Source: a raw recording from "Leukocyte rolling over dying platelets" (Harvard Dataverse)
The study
Leukocytes are perfused through flow chambers over dying or healthy platelet monolayers at flow rates giving different shear rates, to assess binding kinetics and interaction strength. Species, leukocyte subtype and platelet treatment are not recorded.

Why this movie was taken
It is recording 1 of 8 made in sequence in one 300 µm wide channel, at shear rates of 100 to 1800 per second; this one is at 100 per second. The file is labelled 'spread', taken to mean spread platelets and probably the healthy condition, which is not stated. Notes list 100 µg/ml fibrinogen, presumably the coating. Single panel, DIC transmitted light, no fluorescent marker. By size, large round cells are inferred to be leukocytes and small surface bodies platelets. Flow is inferred to run bottom to top. 40x objective, 0.324 µm per pixel, field 218 x 166 µm. 132 frames over 129.7 s, 1 s apart except the first (0.5 s) and last (0.3 s) intervals; 80 ms exposure, so free-flowing cells can appear as streaks. Time of flow onset is unknown. The brighter first frame, whole-field brightness shifts and clipped highlights are acquisition artefacts. Not selected for content; may be uneventful.

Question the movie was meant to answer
How, if at all, do leukocytes interact with surface-bound platelets at this shear rate?

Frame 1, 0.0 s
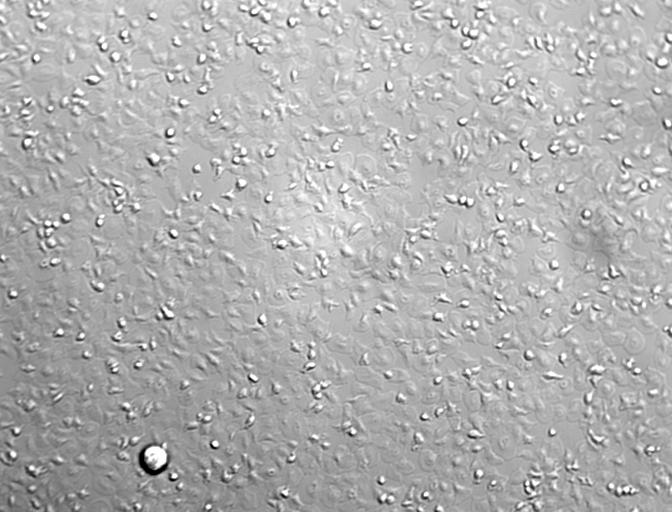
Platelets carpet the chamber floor, presumably held to fibrinogen through the integrin αIIbβ3. Many have flattened into thin, faintly outlined discs with a raised centre, the "fried-egg" form of full spreading, while others are angular or spindle-shaped, and numerous compact, highly refractile bodies look less spread or rounded up. Patches of bare coating remain between them. DIC shape alone cannot say which platelets are activated, healthy or dying.

In other work, activated platelets expose P-selectin, whose fast bonds with leukocyte PSGL-1 support tethering and rolling. Firm arrest then typically follows when leukocyte Mac-1 engages platelet GPIbα or bound fibrinogen. The experiment tests whether such bonds form and hold against drag, starting at 100 per second, a low, venous-like shear.

One probable leukocyte, round and about 9 µm across, sits over the platelet layer near the presumed upstream end. If flow is already running, a free cell skimming the wall should travel a few hundred micrometres per second and smear by more than its own diameter in 80 ms. Its sharp outline therefore suggests it is held or moving slowly. Its unflattened shape gives no sign of spreading, and one frame cannot separate rolling from arrest, or platelet binding from direct attachment to fibrinogen.

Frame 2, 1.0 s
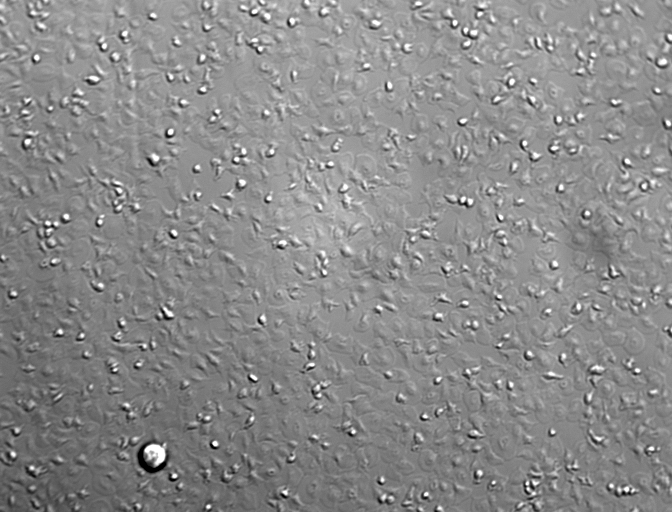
The leukocyte is held by adhesive bonds but still yields slightly to the flow. It shifts just under 1 µm in the presumed downstream direction while the platelets around it stay put, including the small one touching its downstream edge, so this is real movement rather than stage drift. This first interval lasts only about half a second by the file's timing, giving roughly 1.5 µm/s; a free cell skimming the wall should cover more than 100 µm in that time, so bonds are probably carrying nearly all of the drag.

This could be very slow rolling, with rear bonds breaking as new ones form ahead, or an anchored cell creeping as its tethers stretch. Clipped highlights hide whether it rotated. It remains round, with no visible spreading, and its ligand could still be a platelet or bare fibrinogen.

A faint straight streak along the flow axis, far downstream of this cell, is probably an unbound cell passing during the exposure, which would mean flow is on. The platelets show no visible detachment or shape change.

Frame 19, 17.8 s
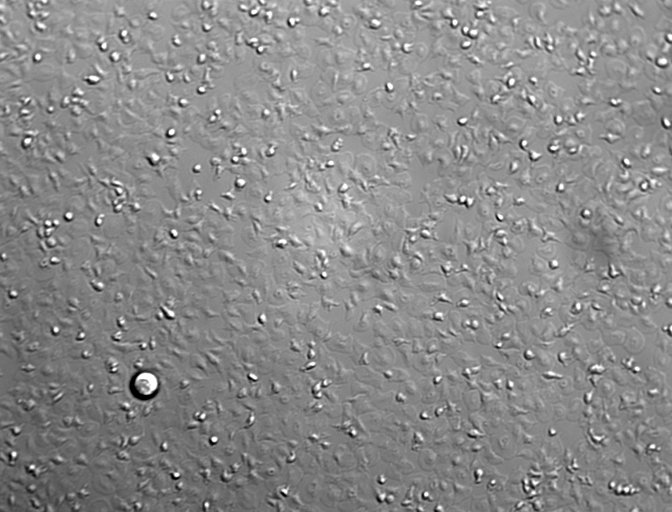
The leukocyte is moving by slow, adhesion-braked motion, very probably rolling. It has travelled about 23 µm downstream since 1.0 s, some 2.5 cell diameters, which makes creep around one fixed anchor unlikely. Its internal shading also changes between frames, consistent with rotation, though clipping prevents proof.

Its mean speed is about 1.4 µm/s, over a hundredfold below that expected for a free near-wall cell. Passing streaks along the flow axis support ongoing flow. The pace is uneven: it slows to roughly 0.7 µm/s by 9.9–11.9 s, then averages about 2.6 µm/s until 14.9 s before slowing again. Bond number or strength probably varies along its path as rear bonds break and new ones form ahead. P-selectin–PSGL-1 is a plausible pair, but untested here.

The cell stays round, without visible spreading or arrest. The small platelet it touched earlier remains in place after it passes, so this contact did not strip it away.

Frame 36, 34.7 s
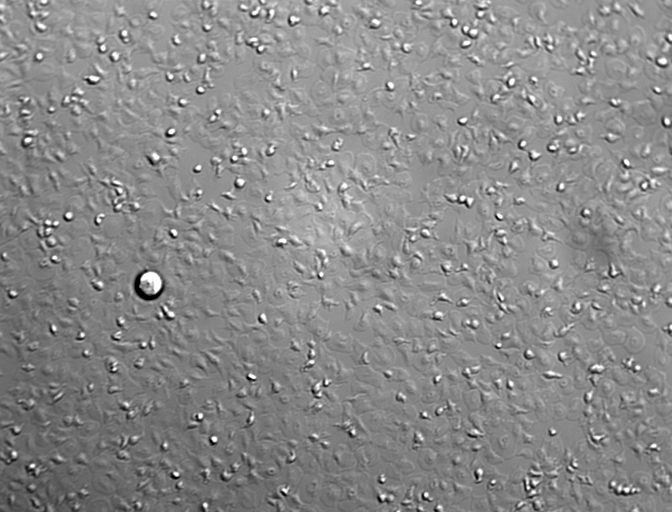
The leukocyte keeps rolling, its bonds turning over fast enough to let it advance without ever letting go. It covers another 32 µm or so, averaging about 1.9 µm/s, and its internal mottling keeps changing position, which further supports rotation.

The braking varies more than tenfold. The cell averages about 1.4 µm/s, then 4 µm/s over 23.8–25.7 s with a brief peak near 6. It slows unevenly after that, with further bursts of 2–4 µm/s, to a low of about 0.4 µm/s at 33.7 s. A sideways drift of about 2 µm in the seconds before the fastest stretch could mean that off-centre bonds gave way, but this is a guess. Two compact platelets lie in its path: the cell moves at 1.0–1.3 µm/s as its leading edge reaches them, then speeds up over them. It is slowest where few compact ones are visible, so these are not obviously its strongest anchors. Flattened platelets or bare fibrinogen could supply the bonds.

Neither those platelets nor the cluster it brushes is dislodged. With the cell still round, the final slowing is not yet evidence of firm arrest.

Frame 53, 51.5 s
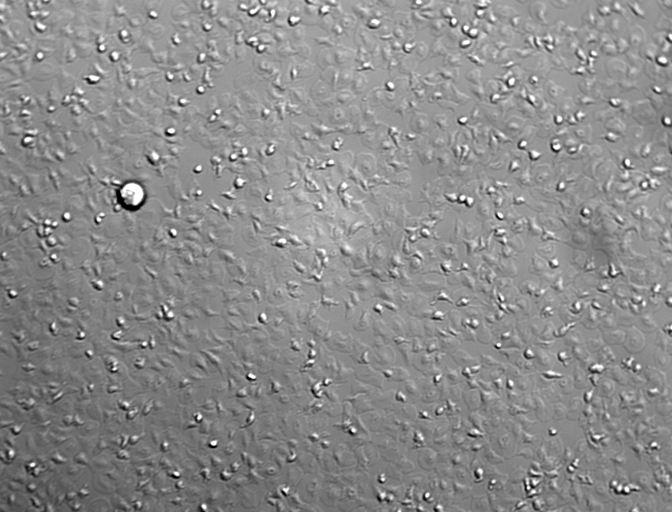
The leukocyte keeps rolling, so its slowing at 34.7 s was not the start of firm arrest. It travels about 29 µm more, averaging 1.7 µm/s, while its internal mottling keeps rearranging, as expected if it turns. The pace eases to about 0.5 µm/s by 40.6 s, then averages nearly 3 µm/s over the next 3 s and varies between about 1 and 2.3 µm/s after that, so bonds still form and break at a fluctuating balance.

The cell slows to about 1.1 µm/s at 47.5–49.5 s as its edge meets a compact platelet cluster, then speeds up to more than 3 µm/s as it overlaps and passes it. The cluster may therefore brake it briefly, or simply be a small obstacle, but it does not stop it, and its visible part stays in place.

The leukocyte also drifts about 6 µm sideways. Some 2 µm of this is simply the flow direction, because unbound cells streak at the same slight slant; the rest brings the cell back from its earlier excursion the other way. Unevenly placed bonds may cause such small side-to-side wander. With its outline still round, nothing indicates a switch to integrin-mediated arrest and spreading.

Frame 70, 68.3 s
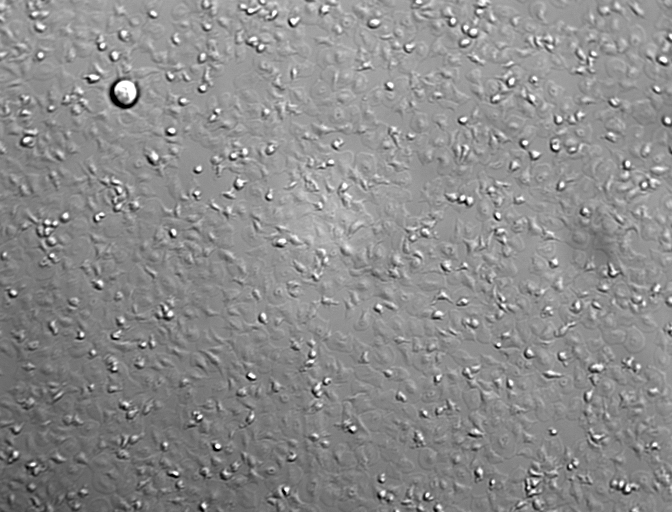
The leukocyte keeps rolling, and its bonds still turn over about as fast as before: it advances about 33 µm, averaging 2 µm/s, while streaks of unbound cells show that flow continues. That makes roughly 117 µm, some 12 cell diameters, since 1.0 s with no visible release.

The cell runs at about 3–5 µm/s as it crosses and leaves the compact cluster, then slows to about 1.3 µm/s by 59.4 s, alternates between 1 and 2.7 µm/s, and ends at only 0.4 µm/s. Both slow phases fall where mainly faint, flattened platelets and bare coating lie beneath it. Compact platelets are therefore not needed for braking; spread platelets or fibrinogen must supply some of it, though DIC cannot show which. The cluster is now fully uncovered and still in place, so the contact did not visibly strip it.

The path slants sideways by about 2 µm, just as the streaks of unbound cells do, so here the leukocyte simply follows the flow and shows no net steering by uneven bonds. With the cell still round and moving, there is no sign that signalling during rolling has led to arrest.

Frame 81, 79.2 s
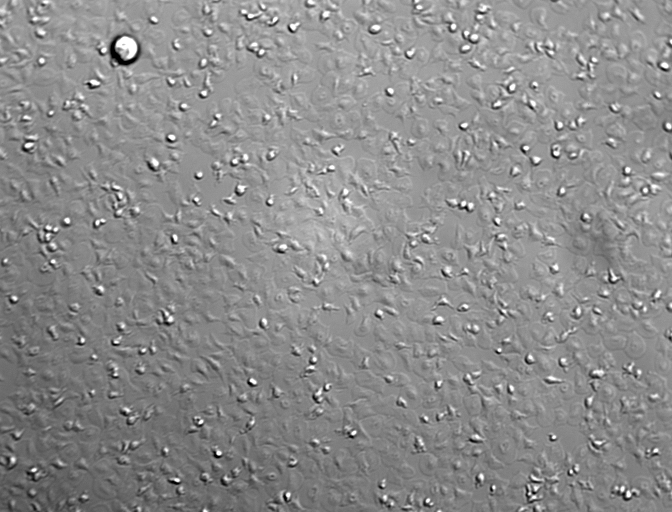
The leukocyte is still rolling, but now in a more stop-and-go way, as expected when a small, changing number of bonds carries the drag. It advances about 16 µm over the platelets, averaging 1.5 µm/s, after allowing for a roughly 2 µm shift of the whole field near the end.

It almost stalls until 70.3 s, at about 0.5 µm/s, the slowest stretch described so far. It then surges at about 2.5 µm/s for 3 s, slows to 0.7, and recovers to nearly 2. The near-stall happens over faint, spread platelets and bare coating, but the second slowing begins as the cell's edge meets a compact platelet. Compact platelets may therefore brake it at times, though one coincidence does not show that, and the cell soon moves on.

Each pause could be a brief cluster of stronger bonds, perhaps including integrins, but recovery within seconds and the still-round outline argue against stable arrest. The platelet carpet shows no clear stripping.

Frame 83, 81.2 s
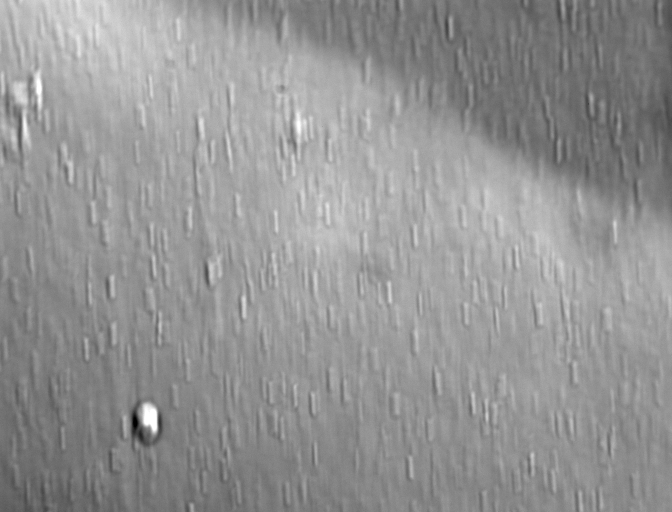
The leukocyte very probably stays bound to the same patch of platelets while the operator moves the chamber to follow it or find a new area. It appears to jump about 120 µm against the flow, but the platelets make the same jump. The small platelet beside it and a compact one slightly upstream keep nearly the same spacing from it, so its own progress is at most a few micrometres in 2 s. That fits continued slow rolling, but is too small and blurred to separate from a brief pause. An unbound cell should have been carried a few hundred micrometres away.

The parallel streaks are therefore smeared platelets, not a burst of free cells, and the leukocyte's elongation is largely motion blur rather than tether stretching or spreading. The thin platelet margins fade through defocus and motion blur, not retraction or detachment. Platelets continue across the dark diagonal shadow, so it marks no visible break in the carpet. Adhesion to the newly arriving downstream area cannot yet be judged.

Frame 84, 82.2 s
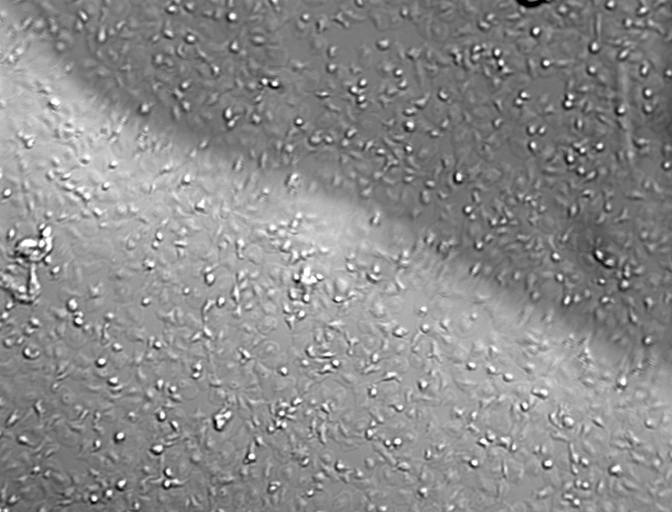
The leukocyte has left the view because the chamber moved, not because its bonds failed. The platelets shift about 50 µm against the flow in this second, and the same shift carries the cell's last position roughly 20 µm beyond the upstream edge. Whether it is still rolling cannot be seen from here.

The platelet carpet is in focus again, with thin spread margins, spindle forms and compact bodies all visible, which supports blur rather than retraction in the last note. Its mixture of shapes resembles the first area, and platelets cover both sides of the shadow. A much larger, looped refractile clump, some 20–25 µm long, also sits on the surface; it could be a platelet aggregate or other attached material, which DIC cannot settle.

No leukocyte is clearly held on this stretch, although a dark, curved rim at the downstream edge could be part of one. A faint streak along the flow, beside sharp platelets, is probably an unbound cell covering some 30 µm in one exposure, or roughly 300 µm/s after allowing for its own length. Similar streaks recurred throughout the earlier view while only one leukocyte was held there, so most cells appear to pass without lasting capture.

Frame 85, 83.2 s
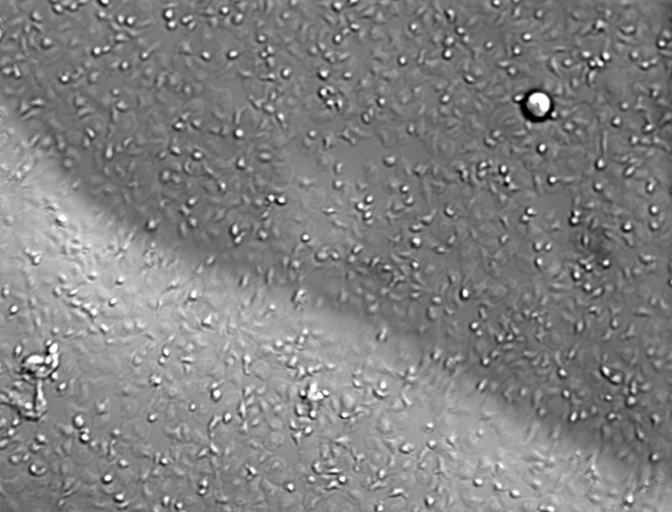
A second leukocyte appears to be held on the platelet carpet, so adhesion is not peculiar to the first cell. The chamber moves about another 38 µm, bringing in the rest of the dark rim from the last frame. It belongs to a round, highly refractile cell roughly 11 µm across including that rim. Measured against the platelet just upstream, the cell's trailing edge has advanced at most about 2 µm, whereas an unbound cell should cover a few hundred micrometres in that second. Bonds are therefore probably carrying most of the drag, but slow rolling and a pause cannot be separated yet.

Small bodies, probably platelets, touch its edges, though its ligand could still be fibrinogen. The outline shows no spreading.

The faint streak has vanished while nearby platelets stayed attached, supporting an unbound cell carried off by flow. Two held cells among many passing streaks still make lasting capture the exception, but do not give a capture rate.

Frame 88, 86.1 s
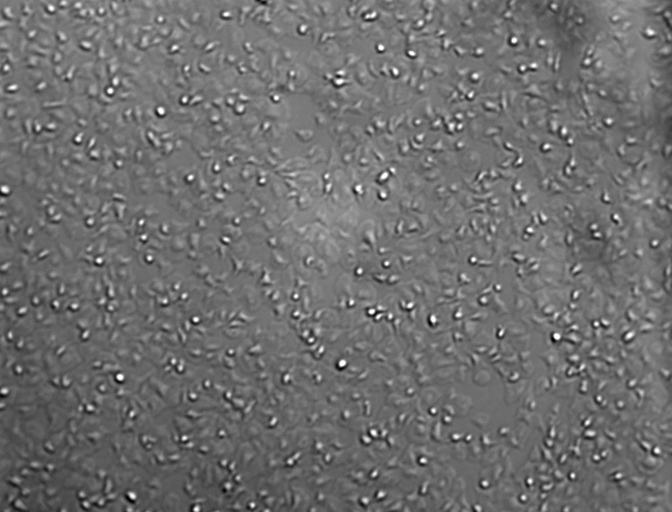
The second leukocyte stays bound for at least another second, supporting the view that more than one cell can form load-bearing bonds here. As the chamber moves about 70 µm by 84.2 s, the cell and the compact platelet just upstream shift almost together. The cell gains only about 1 µm on the platelets, in the downstream direction. That fits slow rolling, but with motion blur it could equally be a pause. The cell stays round, with no visible spreading.

It is gone by 85.1 s, but this is not release: the platelets shift roughly another 88 µm, enough to carry its last position almost 30 µm beyond the upstream edge. At the first leukocyte's pace it could roll back into view within about 20 s.

The newly viewed carpet again mixes faint spread platelets, compact bodies and bare gaps. Between 85.1 and 86.1 s its platelets shift together by about 3 µm, with no clear detachment. No leukocyte is clearly held here, so adhesion looks sparse on this stretch, though platelet coverage resembles that elsewhere. A dark trace at the downstream edge is too incomplete to identify.

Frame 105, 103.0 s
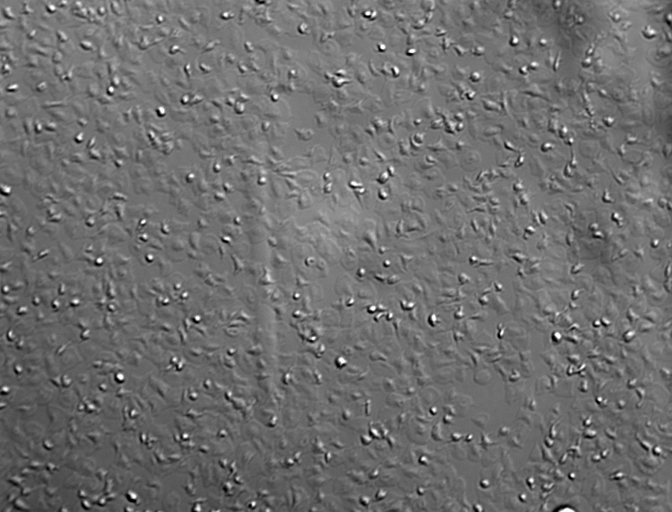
The platelet carpet stays firmly attached under flow, and no leukocyte is seen held on this stretch for most of these 17 s, so bound cells remain sparse. Platelet positions barely change. Their margins look crisper because focus improves by 92.1 s, not because they spread further. One compact platelet, or pair, near mid-field changes orientation slightly after that without leaving, perhaps pivoting on a small attachment. The dark trace at the downstream edge stays put, so it is probably surface-bound material, not a rolling cell.

A faint, defocused streak now runs about 90 µm along the flow axis, implying an unbound cell at roughly 1,000 µm/s. At this shear, that speed puts its centre about 10 µm above the surface, leaving a gap of several micrometres that adhesion molecules cannot bridge. Some cells may therefore fail to bind simply because they never touch the surface.

A sharp, highly refractile rim has entered at the upstream edge since 100.0 s. It is very probably the second leukocyte rolling back into view. The chamber movement left that cell just under 30 µm upstream, almost exactly on this line along the flow, and about 25 µm of travel in 19 s gives 1.3 µm/s, the same pace as the first cell. Its bonds would then have held throughout.

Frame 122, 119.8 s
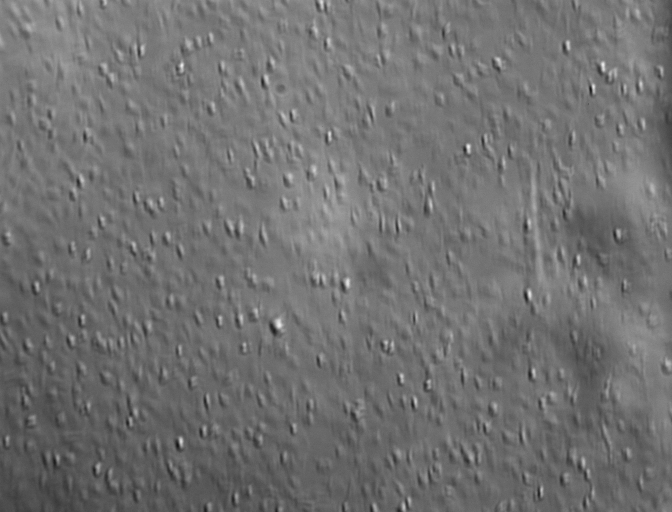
A leukocyte rolls slowly into view over the platelets, confirming that the rim seen at 103.0 s was an adherent cell. Its leading edge advances about 13 µm by 116.8 s, near 1 µm/s, while the platelets around it stay attached. Its internal mottling rearranges as it goes, consistent with rotation. It remains round, about 11 µm across, with no sign of arrest or spreading.

Its pace is uneven, like the first cell's. It speeds up to about 2 µm/s as its front meets and covers a small compact platelet near 111 s, crawls at about 0.6 µm/s over the next 5 s, then surges at more than 2 µm/s in the second to 117.8 s. It also veers about 4 µm to one side of the flow direction marked by streaking free cells, so unevenly placed bonds may be steering it, though this is a guess.

This is very probably the second leukocyte again: its size, line of travel and pace all fit. If so, it has rolled for more than 30 s without release.

By 118.8 s the chamber has moved again, so the cell's absence at 119.8 s is not release, and the platelets' elongation is motion blur. One faint streak, much longer than that blur, is probably an unbound cell, so flow continues.

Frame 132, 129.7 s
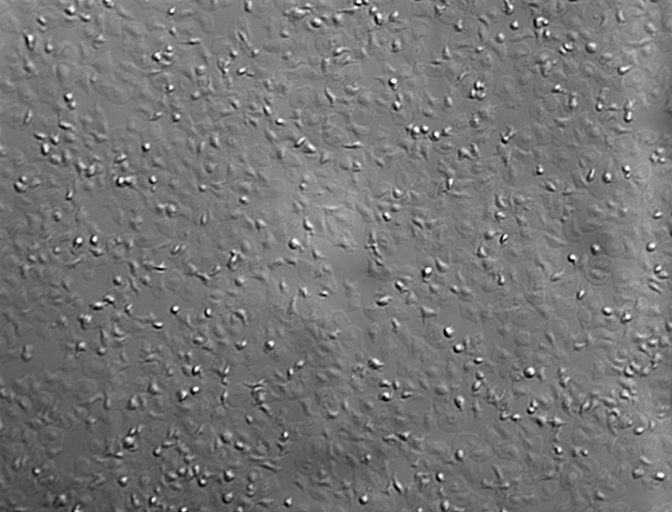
The platelets remain firmly attached, but none of the newly viewed carpet clearly holds a leukocyte, so adhesion stays sparse even where platelet coverage looks similar. The chamber moves roughly 90 µm between 121.8 and 126.7 s, then stops. Blurred platelets at 122.8 s regain their thin margins by 124.7 s, so these cells did not retract and re-spread. Over the last 3 s, flattened discs, spindle forms and compact bodies hold their positions without visible detachment. A faint streak along the flow at 124.7 s is probably an unbound cell, suggesting that flow continues.

Across the recording, the few leukocytes that bind at 100 per second move slowly. Probably only two were seen, one of them twice, and both roll at about 1–2 µm/s on average, braked by short-lived bonds, while many more pass unbound. None visibly releases, arrests firmly or spreads. P-selectin–PSGL-1 bonding is plausible, but DIC cannot separate platelet ligands from fibrinogen, and the moving field gives no reliable capture rate.

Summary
Platelets, presumably anchored to fibrinogen through αIIbβ3, carpet the chamber floor as flattened discs, spindles and compact bodies, with bare gaps between them. They form a surface on which a few leukocytes roll. From 1.0 to 79.2 s, one leukocyte travels about 133 µm, averaging 1.7 µm/s, over a hundredfold slower than expected for a free cell near the wall. Its shifting internal mottling suggests rotation, and its speed varies from about 0.3 to nearly 6 µm/s between frames, as expected if a small, changing set of bonds forms ahead and breaks behind.

The chamber then moves (about 79–86 s), so this cell's disappearance is not release. A second leukocyte is held at 83.2–84.2 s and is carried out of view by the chamber. The cell that enters by 103.0 s and rolls at about 1 µm/s until 117.8 s is very probably the same one, because it returns on the same line along the flow at the right pace. Many other cells pass as streaks. No leukocyte visibly arrests, spreads or lets go, and platelets stay attached through 129.7 s.

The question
Partly answered. At 100 per second, a few leukocytes interact with the platelet-covered surface by slow, bond-braked rolling without firm arrest. The first cell's advance between 0.0 and 34.7 s, and on to 79.2 s, shows this best; the second cell repeats it at 103.0–117.8 s. Surface-held leukocytes are absent from much of the carpet, as at 86.1 and 129.7 s, although unbound cells keep streaking past.

The movie does not show whether the bonds are to platelets or exposed fibrinogen, or which molecules form them; P-selectin–PSGL-1 is only plausible. With one shear rate, no dying-platelet comparison and a moving field, it cannot give shear dependence, bond strength or a capture rate.

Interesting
First, compact platelets do not set the pace. The first leukocyte slows at the edge of a compact cluster and then speeds across it (47.5–53.5 s), slows at another compact platelet (74–76 s), and is just as slow over faint, spread platelets and bare coating (67–70 s). Along its whole track, speed shows no clear relation to the compact platelets beneath it. Spread platelets or fibrinogen must supply some of the braking; which one is unknown. Mapping speed against P-selectin and fibrinogen labelling, with blocking antibodies and fibrinogen-only channels, would test it.

Second, rolling for over 100 µm does not lead to arrest. The absence of arrest is clear for the tracked path, but its cause is a guess: integrin activation may be weak, its ligands scarce, or the time too short. On immobilized P-selectin, integrin activation over the whole neutrophil surface takes minutes (PMC9692129), whereas this cell was followed for about 80 s. Arrest is possible in this channel: in the next recording, 4 min later, one leukocyte stays in place for two minutes while another rolls at about 1 µm/s. Longer tracking, and chemokine or Mn²⁺ with and without Mac-1 blockade, would help.

Third, the first leukocyte's sideways travel of almost 10 µm is mostly just the flow direction, since free cells streak at the same slant of about 4°. It wanders only about 2–3 µm to either side of that line. The second veers about 4 µm off it while in view (103.0–117.8 s). Unevenly placed bonds may steer it; confidence is low. Tracking many cells over patterned P-selectin, with flow-tracing beads, would separate adhesion from local flow.

